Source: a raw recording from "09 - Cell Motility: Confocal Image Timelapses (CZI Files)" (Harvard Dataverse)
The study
Live cells carrying a constitutive red reporter were imaged hourly in hydrogels (3D culture inferred) in four sessions. Conditions are Control, Stiff and CondMed (inferred: untreated, stiffened gel, conditioned medium), each with three gels and three fields per gel. Cell type, species and gel composition are not stated.

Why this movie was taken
It is one recording of a collection made for cell tracking, not chosen for what it shows; Control, gel 3, field 1. Left (grey): red reporter, maximum projection of 27 confocal planes (nominal step 5.67 µm). Right: the same signal in red over brightfield, middle plane only, used by the authors to track gel drift. Both panels show one 639 µm field, 1.07 µm/pixel, 10x/0.30. Nine frames, 1 h apart, labelled hours 37-45 (file clocks suggest about 2 h later); hour 0 is undefined. Contrast is fixed and the brightest parts saturate. Drift is uncorrected: motion shared by the whole field is gel or stage drift, and cells can brighten or fade by changing depth. Brightfield also shows objects outside the imaged depth; large round outlines are unidentified.

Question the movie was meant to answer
Do the cells move or change shape in the control gel over 8 h, beyond any shared drift?

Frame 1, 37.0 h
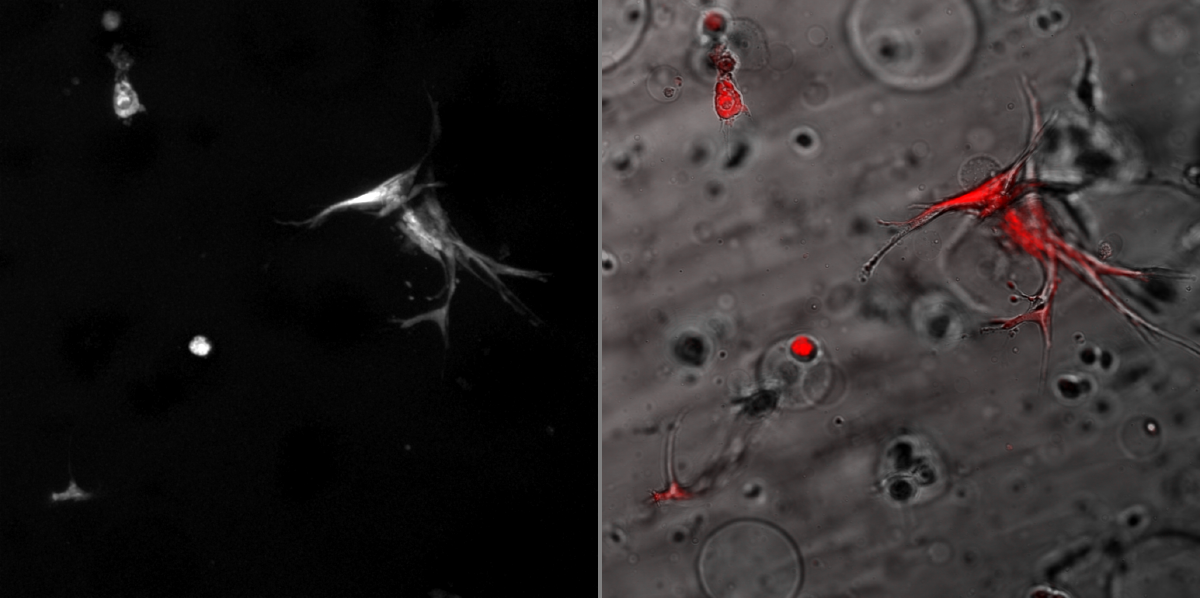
These cells are embedded in a hydrogel, where movement depends on what the matrix allows. In other 3D gels, spread mesenchymal-type cells push out actin- or microtubule-supported processes, grip adhesive sites through integrins and pull with actomyosin. The cell body advances only if the matrix yields, is degraded or offers space. The recording tests whether cells in the control gel do this over 8 h; the constitutive reporter shows cell shape but does not measure contractility or adhesion.

At 37 h the cells are already in different states. At least two overlapping cells have spread into a branched cluster, sending tapering arms in several directions across nearly 300 µm. Such shapes suggest that they have found adhesion and room to extend, and the lengthwise streaks in their bodies may be cytoskeletal bundles or folds. By contrast, one compact cell, about 25 µm across, has no visible processes; it could be unspread, preparing to divide or dying. Toward the upper left, a short-spiked cell excludes the reporter from rounded compartments, perhaps nucleus or vacuoles, beside a rounded body and granular material. A small branched piece at lower left may be one cell's tip. Brightfield also shows branched structures without matching signal, so the reporter may not reveal every cell. One frame cannot show movement.

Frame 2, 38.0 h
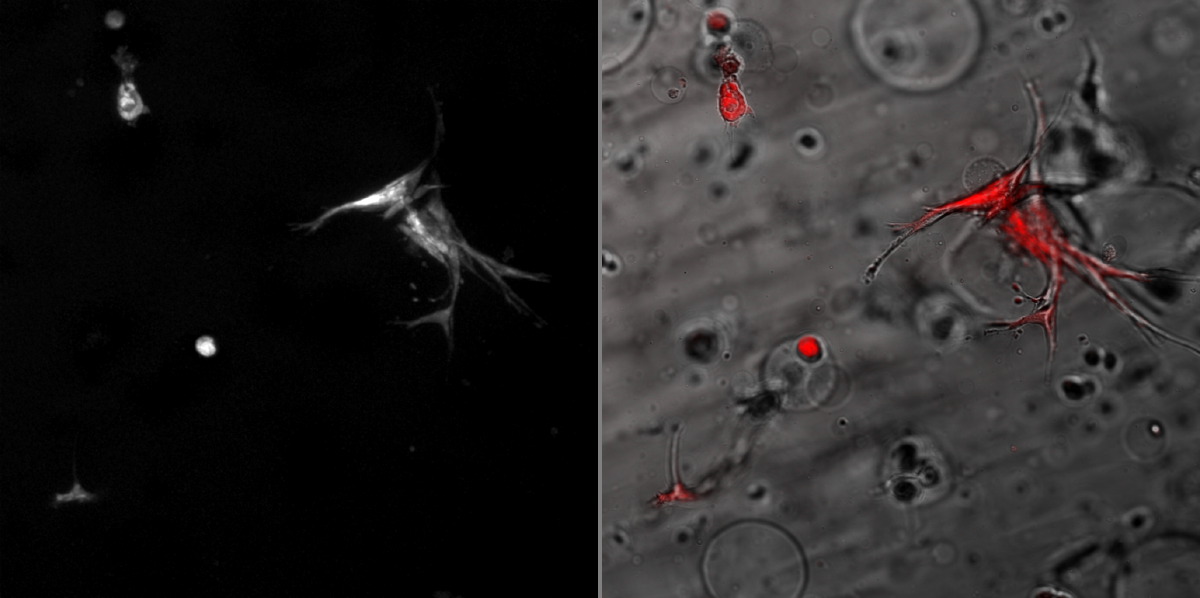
The branched cells keep their hold on the gel while remodelling one arm. Most of the field, cells and debris alike, shifts about 5 µm in the same direction, so that part is drift. Beyond it, the bright arm pointing toward the middle of the field pulls its tip back roughly 10 µm toward the cell body and ends in a short fork instead of one drawn-out point. Probably adhesions at the tip let go while actomyosin drew the process in, and the fork may be new protrusion or side branches left behind. Tilting out of depth could account for part of the shortening.

The weakly labelled process beside this arm barely moves beyond drift, so the retraction is local. The cluster's bodies do not advance either: it is sampling the matrix, not migrating.

The body that does move is a weakly labelled round cell beside the compact one. It travels about 9 µm past particles that stay put, partly toward the compact cell. No process yet shows what draws it, so crawling, pulling through an unseen process, or rolling are all possible.

The compact cell stays round and undivided, and the short-spiked cell keeps its spikes and dark compartments. An hour without change of shape does not settle whether the round cell is dying.

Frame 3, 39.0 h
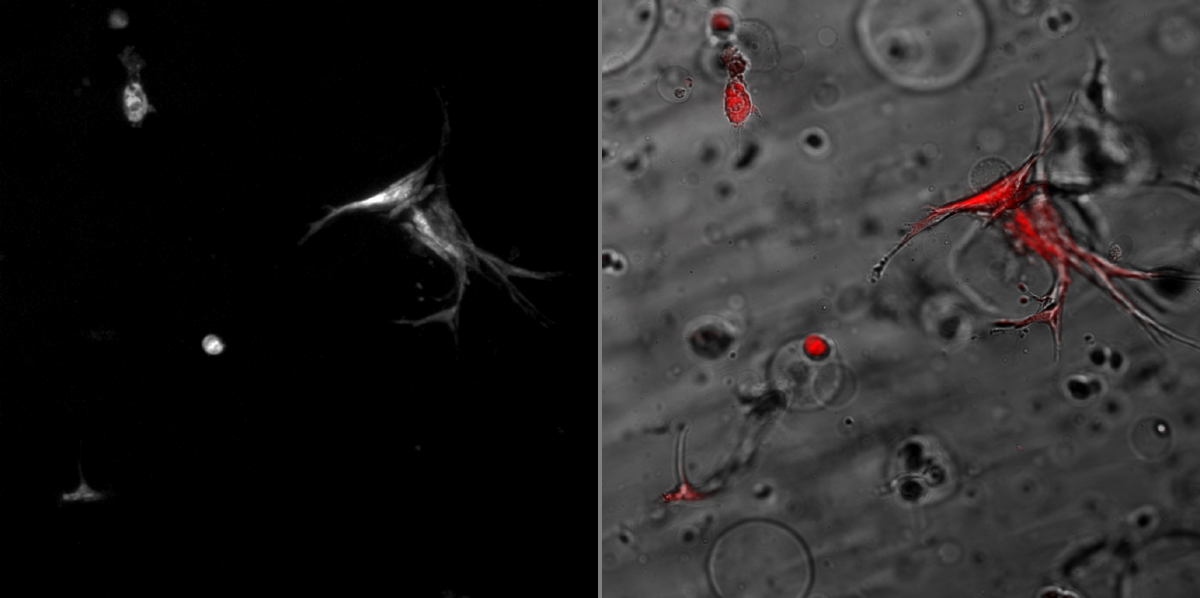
The spread cell redirects its middle-facing arm instead of continuing to withdraw it. After subtracting the shared shift of about 6-7 µm, the outer prong of last hour's fork is gone, leaving at most a short side spike. The other prong now appears as a single, broader tip roughly 15-20 µm farther out, running along the base of the neighbouring weakly labelled process. This favours reading the fork as competing protrusions: probably one lost its adhesion and was drawn in while the other found support and kept extending by actin assembly. Hourly sampling cannot show whether it is the same prong throughout, and tilting could exaggerate either change.

On the cluster's other side, the downward spike loses about 20 µm of its length in both brightfield and reporter, so a second arm is probably withdrawing at the same time, although a tip that leaves the focal plane would also fade from brightfield.

The cell body moves only with the gel, so this exploration has not become migration. The weakly labelled round cell, however, moves another 5 µm toward the compact cell's side and stretches from about 37 to 44 µm long, as a cell pulling itself along would.

The compact cell remains round and undivided, while the short-spiked cell looks slightly longer and narrower, a change too small to call spreading.

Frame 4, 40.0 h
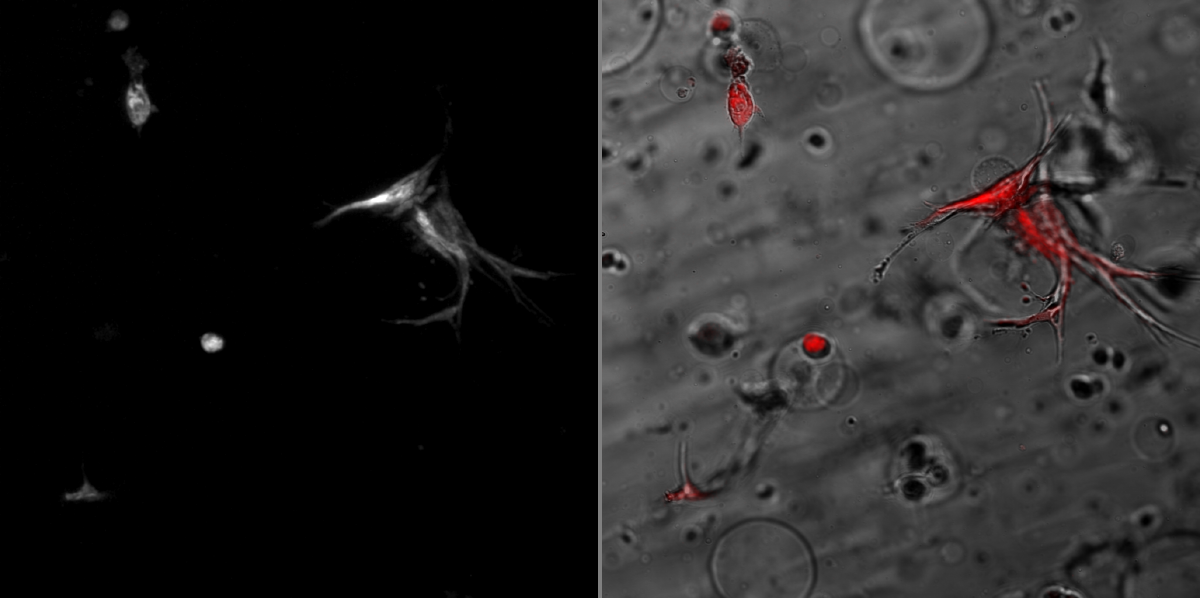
The spread cell gives up the ground its middle-facing arm had gained, while another branch of the cluster lengthens. The reporter-filled tip withdraws about 23 µm, far more than the 2-3 µm shared drift, so the support inferred last hour was short-lived. The beaded strand ahead of it keeps its length and its end in brightfield, but its middle stretch looks thinner than at 37 h. Probably cytoplasm drained back and left a thin tether; reporter is also dimmer in every bright cell than at the start, so some of the loss is only detection.

The lower-left piece truly shortens: its thin upright process loses about 20 µm of outline in brightfield, and the reporter recedes with it. Tilt of the tip out of focus could exaggerate this.

The cluster's lower branch extends its tip about 13 µm, yet the bodies stay put, so these exchanges still do not amount to migration. The weakly labelled round cell creeps only 2 µm more, but a dark process of about 20 µm now points from it toward the compact cell, a plausible tether for its earlier movement. The compact cell, still round, shifts 3-4 µm along the edge of the large round outline beside it.

The short-spiked cell tapers into a spindle as reporter enters a fine process at its lower end, following a thread already faintly visible at 37 h.

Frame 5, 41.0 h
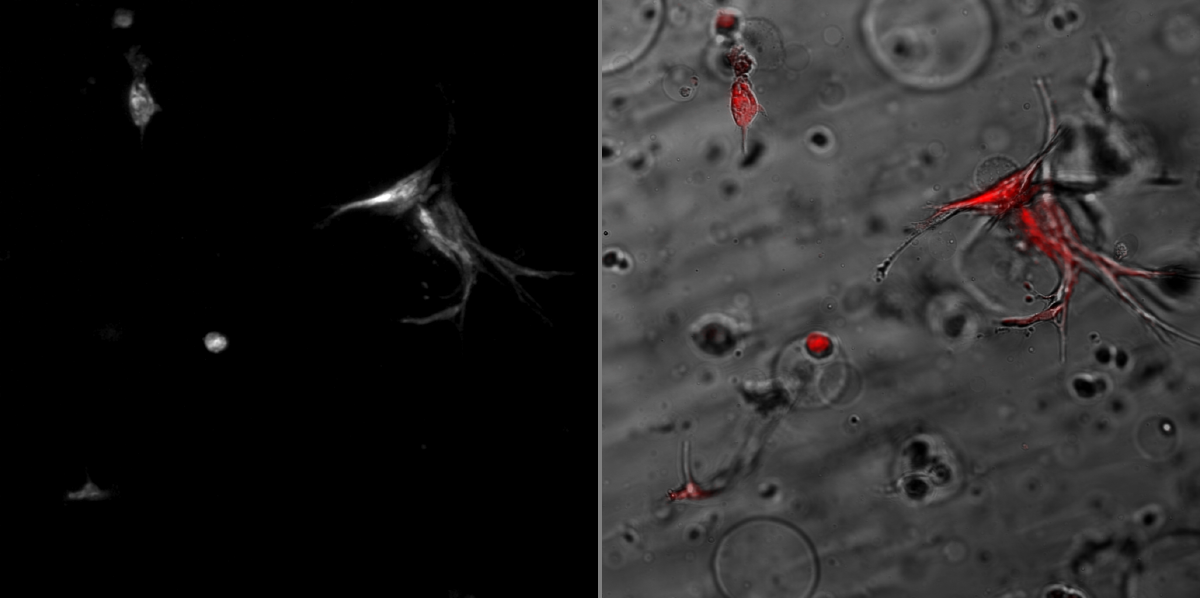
The cluster gives up its latest gain: the lower branch that lengthened last hour draws its reporter-filled tip back about 15 µm, against about 3 µm of shared drift. The downward spike beside it keeps its outline, and its reporter fades little more than it does in other cells, so no withdrawal is shown there. A fine process beside the upward one, seen only in brightfield, also loses about 20 µm, though it may have left the focal plane. Two reporter-filled arms have now extended and then retreated within about an hour or two, which suggests that new tips form only short-lived holds and that actomyosin pulls them in, though neither is measured here. Ocular fibroblasts in collagen generate force through similar "on the spot" protrusion and retraction (PMC2764386).

The middle-facing arm pauses near its withdrawn position, its beaded strand still in place, and the cell bodies move only with the gel. Exploration still produces no net advance.

The spindle cell makes a clear gain: reporter reaches about 13 µm farther down its lower process, which also stands out in brightfield, so the cell is polarising. The weakly labelled round cell stops, moving less than 1 µm, and stays stretched with its process toward the compact cell still out, perhaps under tension. The compact cell remains round and undivided.

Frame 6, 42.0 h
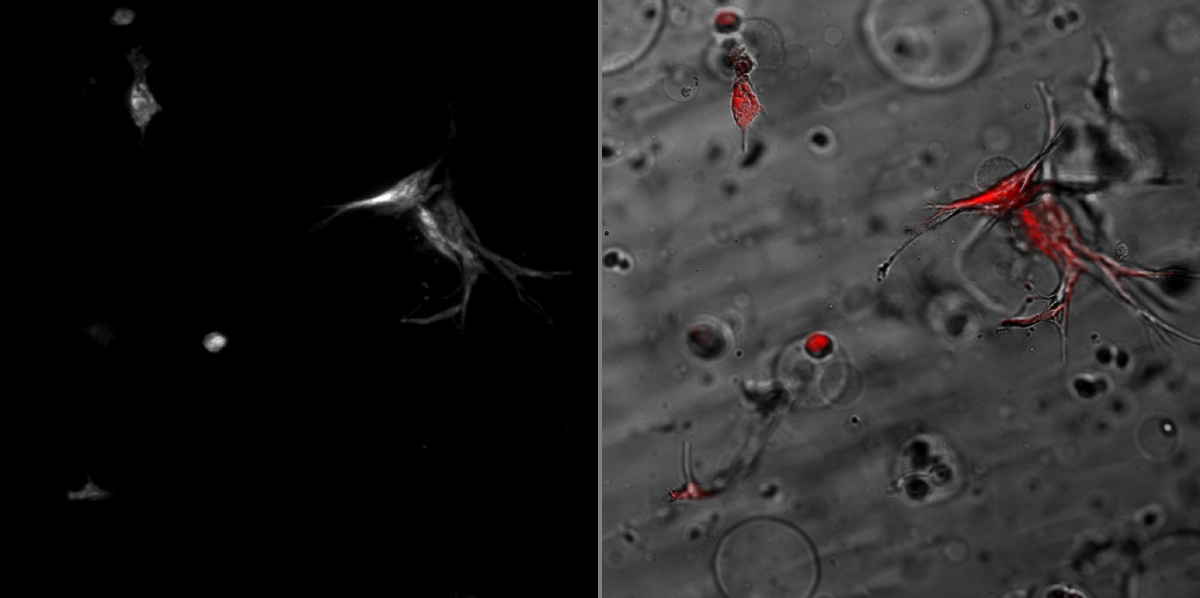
The weakly labelled cell beside the compact round cell appears to let go of the gel and spring back. Its body shifts about 12 µm away from the compact cell while neighbouring particles move by no more than about 1 µm, so this is not shared drift, and it undoes most of the approach made since 37 h. The dark process that pointed toward the compact cell disappears, the outline becomes smoother and slightly smaller, and the reporter signal strengthens while other cells do not brighten. Probably the process lost its grip and the stretched cell recoiled, as a detaching, dying or pre-mitotic cell might. Rotation or a change of depth could produce part of this, and its blurred, ringed edge keeps that option open.

The cluster gains a new link: an oblique strand, roughly 25-30 µm long and absent an hour ago, runs from a beaded tip near the downward spike to the end of the lower branch, in both brightfield and reporter. It is probably a fresh protrusion or a fibre drawn out between two touching tips, unless one swung into focus. Faint reporter also creeps roughly 10-15 µm down the middle-facing beaded strand. The lower branch does not recover its lost length, and the bodies do not advance.

The spindle cell's lower process has stopped lengthening, so its polarisation pauses. The compact cell remains undivided.

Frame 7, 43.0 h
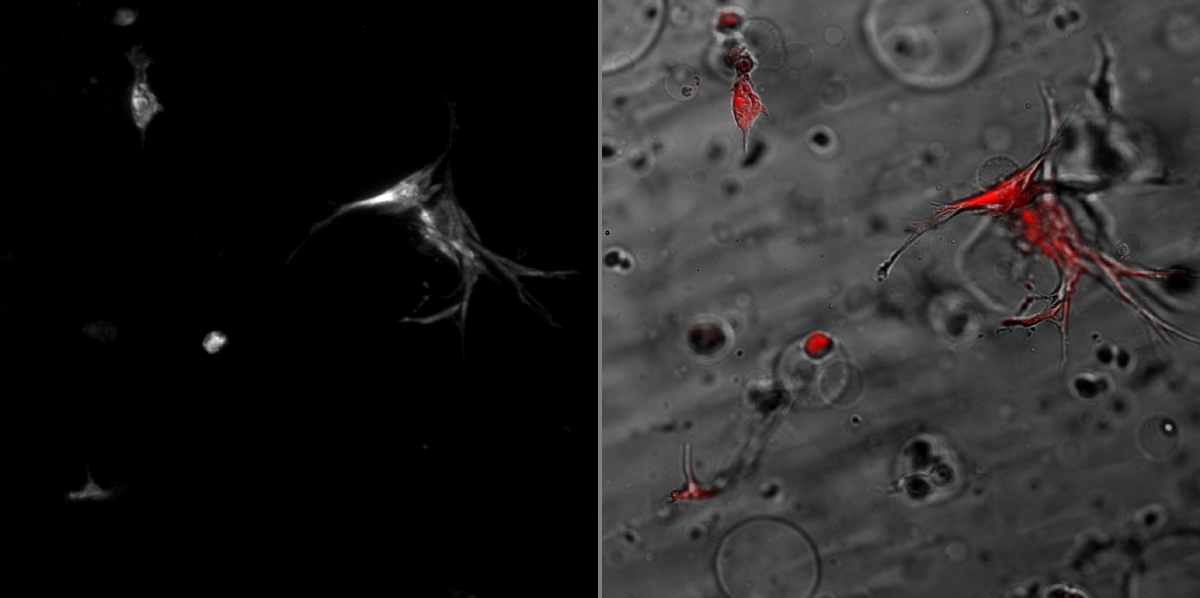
The spread cell refills the thin strand ahead of its middle-facing arm: faint reporter now reaches about 35 µm farther along it, almost to the beaded end. The strand's middle stretch also thickens in brightfield, which brighter fluorescence cannot explain. The strand is therefore probably a live process that stays attached while its contents thin and refill, perhaps by actin- or pressure-driven flow.

Reporter also becomes clearer in the cluster's upward process, its downward spike and the upright process of the separate lower-left piece, while their brightfield outlines barely change. Such simultaneous recovery in separate cells points to brighter imaging rather than coordinated protrusion. The fine process beside the upward one, seen only in brightfield, reaches out again by about 20 µm, and the oblique strand at the lower branch persists and looks thicker, so the cluster's fine processes keep changing.

The cell bodies do not advance. The spindle cell holds its shape. The compact cell remains undivided. Its weakly labelled neighbour, without its process, shifts about another 4 µm, neither toward nor away from the compact cell, and its reporter signal strengthens further; a cell with little hold on the gel might drift or turn this way.

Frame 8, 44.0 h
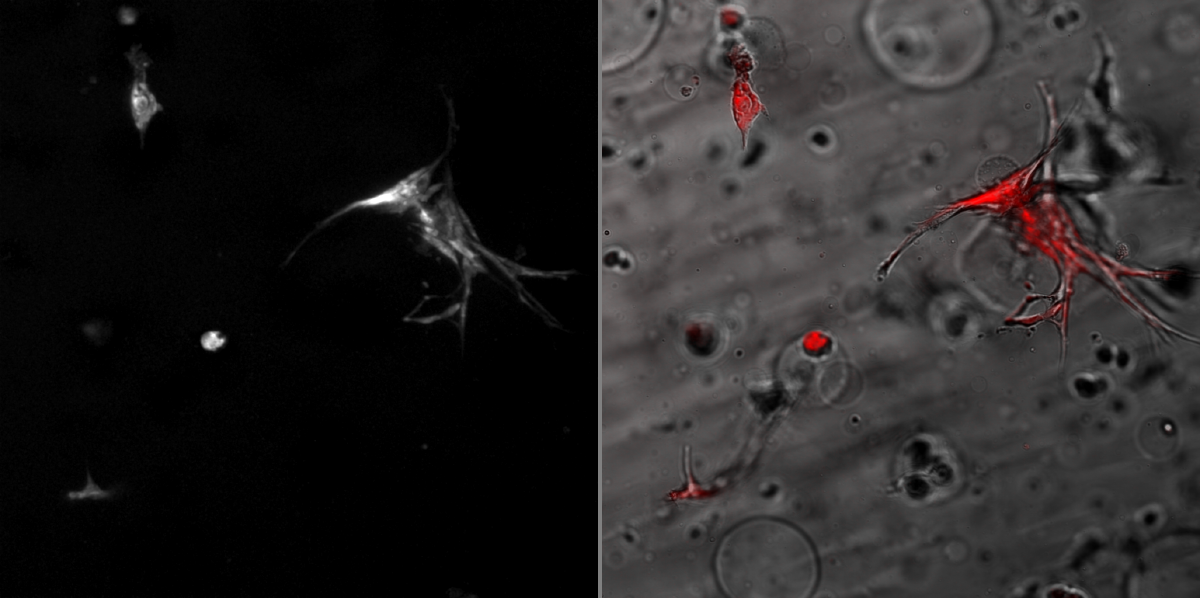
The middle-facing arm fills with cytoplasm without reaching farther. Reporter now runs as a smooth, thicker taper almost to the beaded end, while the tip stays within about 2 µm of its last position. The strand again thickens in brightfield, supporting a live, anchored process whose contents thin and refill, probably through cytoplasmic flow. Reporter is brighter in other cells too, so part of the gain is imaging.

Below it, the oblique strand that appeared at 42 h fills with continuous reporter from the bead to the lower branch's tip and closes an angular loop. The strand was already present in brightfield, so this is probably cytoplasm entering a recently formed process, though crossing at different depths could mimic a junction. The branch tip itself draws back only about 5 µm.

The compact cell gains a dark notch at one edge and flattens slightly; a vacuole, blebbing or rotation could cause this, and it remains undivided. Its weak neighbour slips about another 5 µm away and brightens further, still without a visible process to hold it. The spindle cell and the cluster's bodies stay put.

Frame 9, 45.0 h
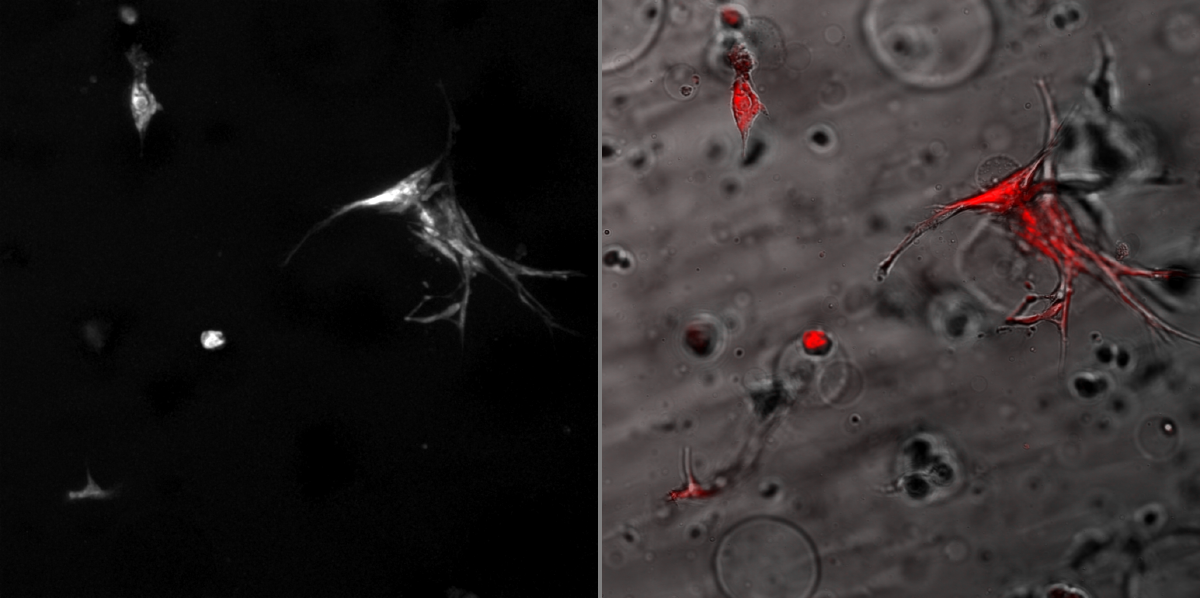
The cluster ends the recording anchored: its bodies and middle-facing tip stay within about 2 µm, with almost no shared drift. Faint reporter reaches roughly 5 µm farther along the upper of the two arms pointing away from the middle and about 14 µm farther along the lower one, which follows an outline already visible in brightfield. Cytoplasm probably refilled thin, existing processes, though better detection could look the same, since reporter brightens in most other cells too. The loop at the lower branch persists, and its upper strand now runs more clearly back toward the downward spike. That fits a branched process from the same cluster better than a chance line of beads, but overlap in depth remains possible.

The compact cell looks more angular, with its notch still present, and has not divided. Its weak neighbour shifts about 2 µm and dims, perhaps from a depth change. The spindle cell's lower process may gain several micrometres.

Over 8 h, then, cells in this control gel change shape beyond drift, by local arm retraction and regrowth and by the spindle cell's elongation. No spread body clearly migrates. Two rounded cells do shift against the gel: the compact cell by about 7 µm overall, and the weak one by about 17 µm before it springs back. Traction and detachment could explain the weak cell's path, but rolling or tilt cannot be excluded.

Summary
The spread cells behave as anchored bodies with changeable arms. In other 3D gels, such arms grip through integrins, extend by cytoskeletal assembly and retract by actomyosin pull; none of that is measured here. The gel drifted about 18 µm, mostly by 41 h, and the cluster's bodies moved with it to within about 1 µm. Three arms shortened in both reporter and brightfield: one prong of the middle-facing arm (37 to 39 h), the downward spike (about 20 µm, 38 to 39 h) and the lower-left upright process (about 20 µm, 39 to 40 h). The beaded process ahead of the middle-facing arm lasted throughout but thinned in brightfield by 40-42 h and thickened again at 43-44 h as reporter refilled it. A new strand appeared at 42 h and closed a loop with the lower branch by 44 h. The short-spiked cell became a spindle with a lower process by 41 h, then largely held that shape. A weakly labelled round cell moved about 17 µm toward the compact cell's side by 41 h, showed a process pointing that way, then sprang back about 12 µm at 42 h. The compact cell stayed undivided, shifted about 7 µm and grew notched by 44-45 h.

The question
Partly answered. Cells do change shape beyond drift: the three shortened arms, the new strand and the spindle cell's elongation (37 to 41 h) all show in brightfield. Reporter-only changes are weaker evidence, because brightness in all the bright cells falls to about 55-75% by 41-42 h and recovers by 45 h; the same dip occurs in two other control fields, so it is imaging or handling rather than these cells' behaviour. No spread cell body migrates. Two rounded bodies shift against fixed surroundings: the compact cell by about 7 µm and the weak cell by about 12 µm net, with a reversal. Traction and release, rolling, tilt or passive motion could explain these. One field cannot represent the control condition.

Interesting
1. The middle-facing process keeps its outline and beaded end while reporter drains and refills (39-45 h), and its thickness in brightfield falls and rises too. It could be a stable anchor with pulsing cytoplasmic flow. I am fairly sure the process persists and that its contents change, unsure what drives it. A membrane marker beside the cytosolic reporter, imaged every few minutes, would separate flow from imaging; actomyosin inhibition would test its cause.

2. The weak round cell approaches, stretches, shows a process and then recoils as that process vanishes (37-42 h). It might be pulling on the gel until its hold fails. The movement is fairly sure; traction is a guess, since the cell is out of focus. Gel-bound beads for force mapping, with finer depth sampling, would test it.

3. The compact cell stays unspread for 8 h, slides about 7 µm along the edge of a large round outline, then becomes notched, while spread cells persist nearby. It could be dying, blebbing or confined beside an object it cannot grip. My confidence in any one cause is low. A viability dye, caspase reporter and local stiffness measurements would distinguish them.

